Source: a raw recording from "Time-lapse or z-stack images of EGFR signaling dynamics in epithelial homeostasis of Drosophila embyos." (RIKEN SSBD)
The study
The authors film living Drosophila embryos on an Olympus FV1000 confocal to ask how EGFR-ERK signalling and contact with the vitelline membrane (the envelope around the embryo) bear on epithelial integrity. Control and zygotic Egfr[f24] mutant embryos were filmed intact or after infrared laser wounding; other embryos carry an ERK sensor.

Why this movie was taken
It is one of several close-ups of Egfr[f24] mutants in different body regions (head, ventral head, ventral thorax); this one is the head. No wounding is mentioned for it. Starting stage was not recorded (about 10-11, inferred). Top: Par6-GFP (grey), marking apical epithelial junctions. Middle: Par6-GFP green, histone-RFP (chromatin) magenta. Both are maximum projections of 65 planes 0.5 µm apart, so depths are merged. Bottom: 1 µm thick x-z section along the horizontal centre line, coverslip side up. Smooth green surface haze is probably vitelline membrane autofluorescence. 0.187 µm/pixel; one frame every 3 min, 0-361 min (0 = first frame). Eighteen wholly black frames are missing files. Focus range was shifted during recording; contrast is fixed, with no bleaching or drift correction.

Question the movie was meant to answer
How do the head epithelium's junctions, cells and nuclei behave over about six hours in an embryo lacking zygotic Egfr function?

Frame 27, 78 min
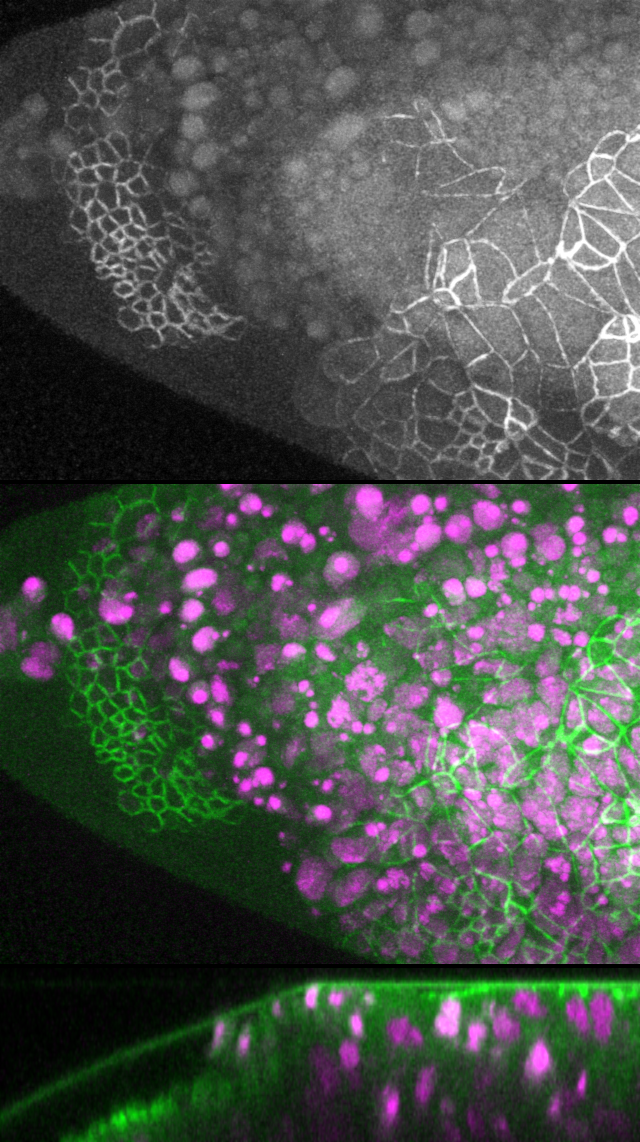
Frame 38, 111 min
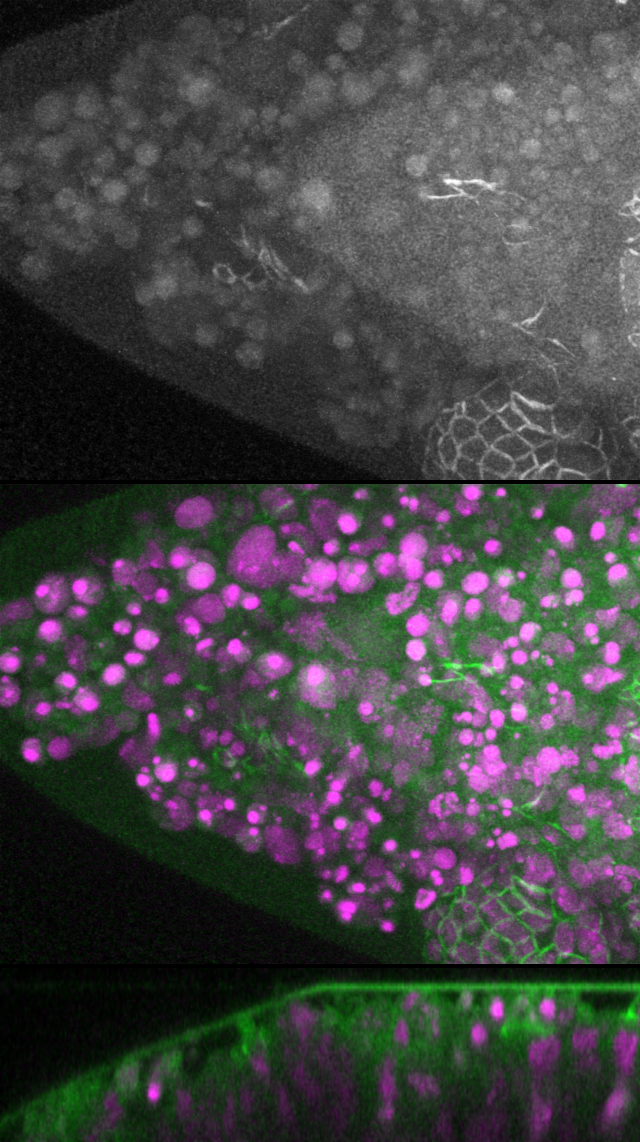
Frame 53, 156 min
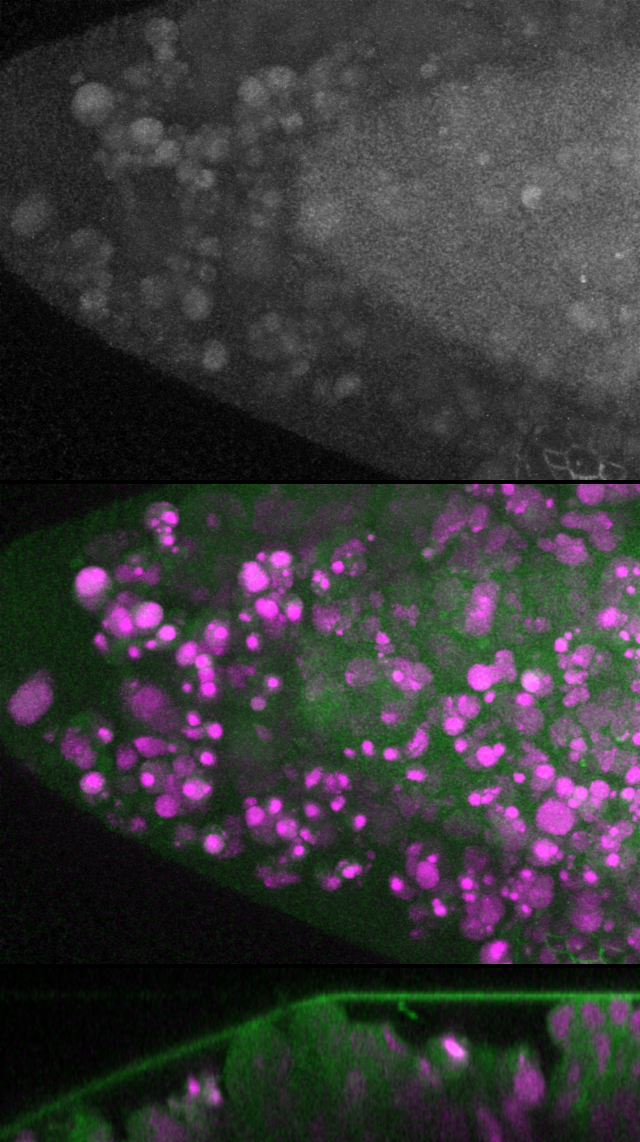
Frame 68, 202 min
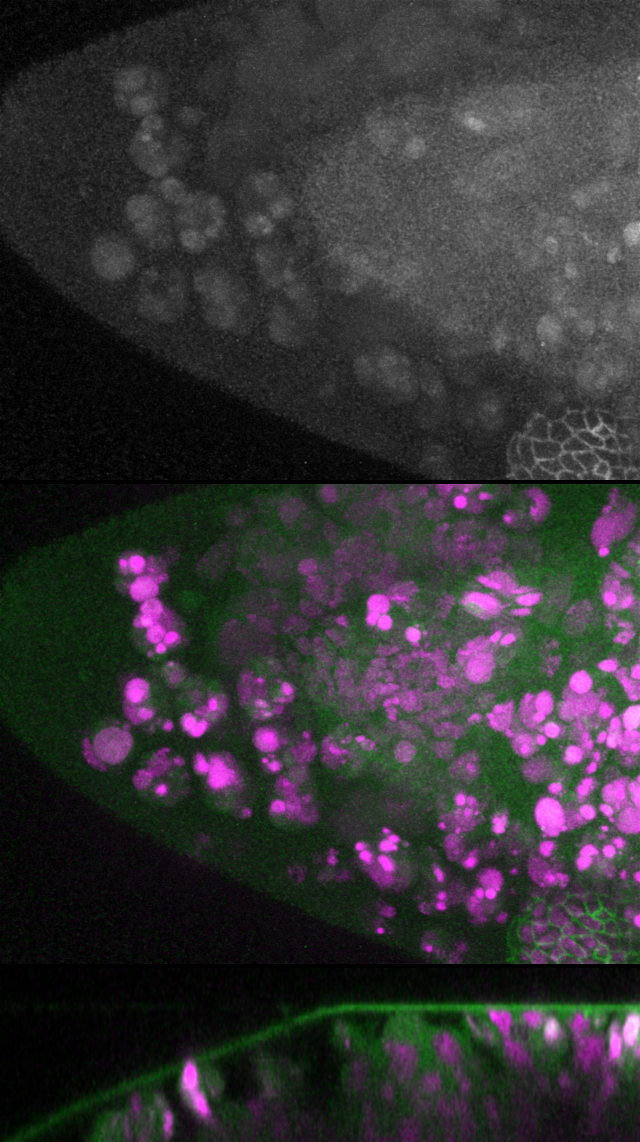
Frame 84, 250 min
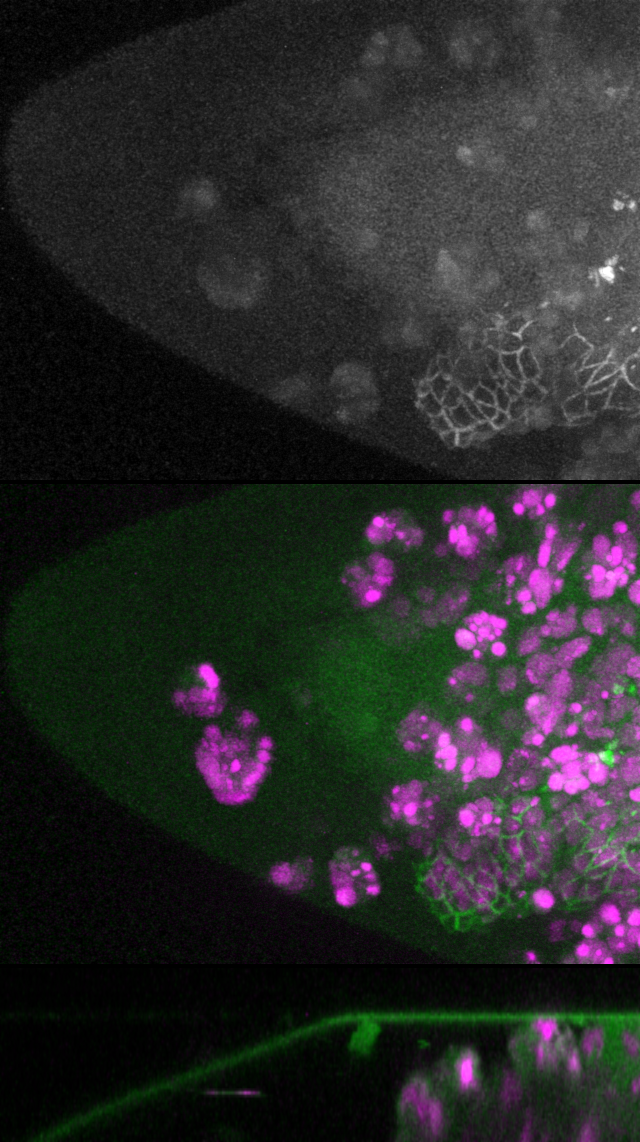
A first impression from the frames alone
A small-celled patch keeps closed junctions for hours beside a sheet that falls apart. Seen: at 78-111 min small closed polygons lie directly next to large stretched cells whose outlines break, and a small-celled patch at the same flank still has closed polygons and even nuclei at 202-226 min. Established: EGFR-ERK signalling restrains hid in embryonic epidermis, so broad death is expected without it. Inference: the patch may be protected by lower tension, a different survival input, identity or maternal Egfr product. Partial exits from the field mean its continuity is likely but not proven.

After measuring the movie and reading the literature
Some skin islands outlast collapse without EGFR
In three of three films of fly embryos lacking their own EGFR, some pieces of skin still have closed cell outlines hours after neighbouring skin has broken up, but this film does not show that one small-celled patch persisted throughout or that its small cells protected it.

The decisive test, following one patch from 78 to 226 min, cannot be done: the tissue slides to the lower border, junction detection reaches zero at 177 min, and several frames are black. "For hours" is therefore not shown for a single patch.

The starting contrast is real, in one cluster. Without zygotic EGFR the head epidermis falls apart. At 78-84 min the lower-right flank carries closed cells with a median apical area of 6.3-8.1 um2 (16-21 cells per frame), beside closed neighbours of 17-31 um2. By 111 min the stretched zone has gone from 216 to 25 um of detected junction, while the flank keeps 124 of 277 um. But the patch does not stay small-celled: its median reaches 18.3 um2 at 114 min with outlines closed. A domed, closed sheet with even nuclei enters from the same border at 186-226 min; it may or may not be the same tissue.

Small apices do not predict survival in the few cases available. The anterior sheet of this film is equally small-celled, yet breaks up at 75-93 min. In the ventral-head movie one long-lived island is small-celled and the other large-celled. The thorax movie keeps a large sheet to 360 min. What repeats, in three of three mutant films, is late-surviving epithelium; no EGFR+ control was available.

The simplest account, inferred, is regional timing: collapse begins in the head, and remnants round up. The source paper, PMC10108703, reports that the head collapses while thoracic ectoderm stays epithelial, and that about 70% of the ventral epidermis is lost by 4 h. It does not describe this patch or the domes. Hid and cleaved caspase rise in most Egfr-mutant epidermis (PMC6231689); why remnants escape for longer is untested, whether by tension, identity or maternal product.

One loose end was tested further. Under closed cells at 294-330 min, the apical line lies more than 3 um below the vitelline membrane (frame median) in 7 of 9 usable frames, against 0 of 6 before collapse. In the ventral-head movie this holds in only 5 of 19 frames, so islands there mostly touch the membrane, in line with the paper's view that detachment triggers collapse. Domes were not tracked, and the paper's detached explants also needed up to 5 h to collapse. This is at most a hint that detachment does not act at once.

Projection can shrink tilted cells and hide deep junctions, and the field edge can make different tissues look like one persistent patch. Neither readily explains the side-by-side contrast at 78-111 min.

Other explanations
1) Same patch continuously present and locally protected (identity, survival input or lower tension): about 20%. For: same flank, edge junctions in most non-black frames to 174 min. Against: junction count 0 at 177 min, areas differ (18.3 versus 8-11 um2), never fully in view. Tension not measurable here.
2) Small apex size itself protective: about 5%. Against: anterior small-celled sheet breaks up; large-celled island survives. For: one small-celled Fig4F island survives.
3) Projection or focus artefact for the 78-111 min contrast: under 5%; both regions share one stack.
4) Maternal Egfr product: not testable; nothing in the film favours it locally.
Separate question, not exclusive with the above: the early patch and late dome are different pieces of tissue, about even odds; the film cannot tell.

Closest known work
Nearest, opened: PMC10108703, same embryos. Same: the Egfr-mutant head collapses while other epidermis keeps Par6 junctions; regional survival is reported. Differs: no patch, no late domes, and detachment from the vitelline membrane is called a key trigger. Left as new: only the description of rounded remnants with closed junctions.
PMC6231689, opened (passages): Egfr[F3] up-regulates hid in most epidermal cells and raises cleaved Dcp1 throughout the stage 12 epidermis; loss of hid removes the latter. Same: survival role. Differs: fixed tissue, no surviving islands in the passages read.
PMC5332939, review, opened (passages): the embryonic phenotype is named 'faint little ball'; a link with rounded remnants is inference.
PMC3620322 and PMC5495517, search results only, not opened: Egfr in dorsal closure.

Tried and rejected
Persistent small size of the patch: rejected, median area roughly triples from 84 to 114 min. Small apices as protective: rejected on one anterior sheet and one large-celled island. Bridging 114-198 min by edge position and closed-cell counts: failed, too little in view. Anterior-zone junction length after about 100 min has a debris floor (20-150 um) and was not used late. Membrane gap: a first measure included bright debris; a second required green above magenta and gave main-movie medians of 3.4-7.6 um at 282-330 min, with 11.4 um at frame 93 (n=16 columns); the last, restricted to columns under closed cells, gave smaller gaps, 2.3-6.4 um, and replaces them. Fig4F does not repeat the gap in most frames. Not possible: wide-field tracking, segment or placode markers, hid, ERK, junction cuts. Searches for surviving islands or rounded remnants in Egfr mutants found no direct description.

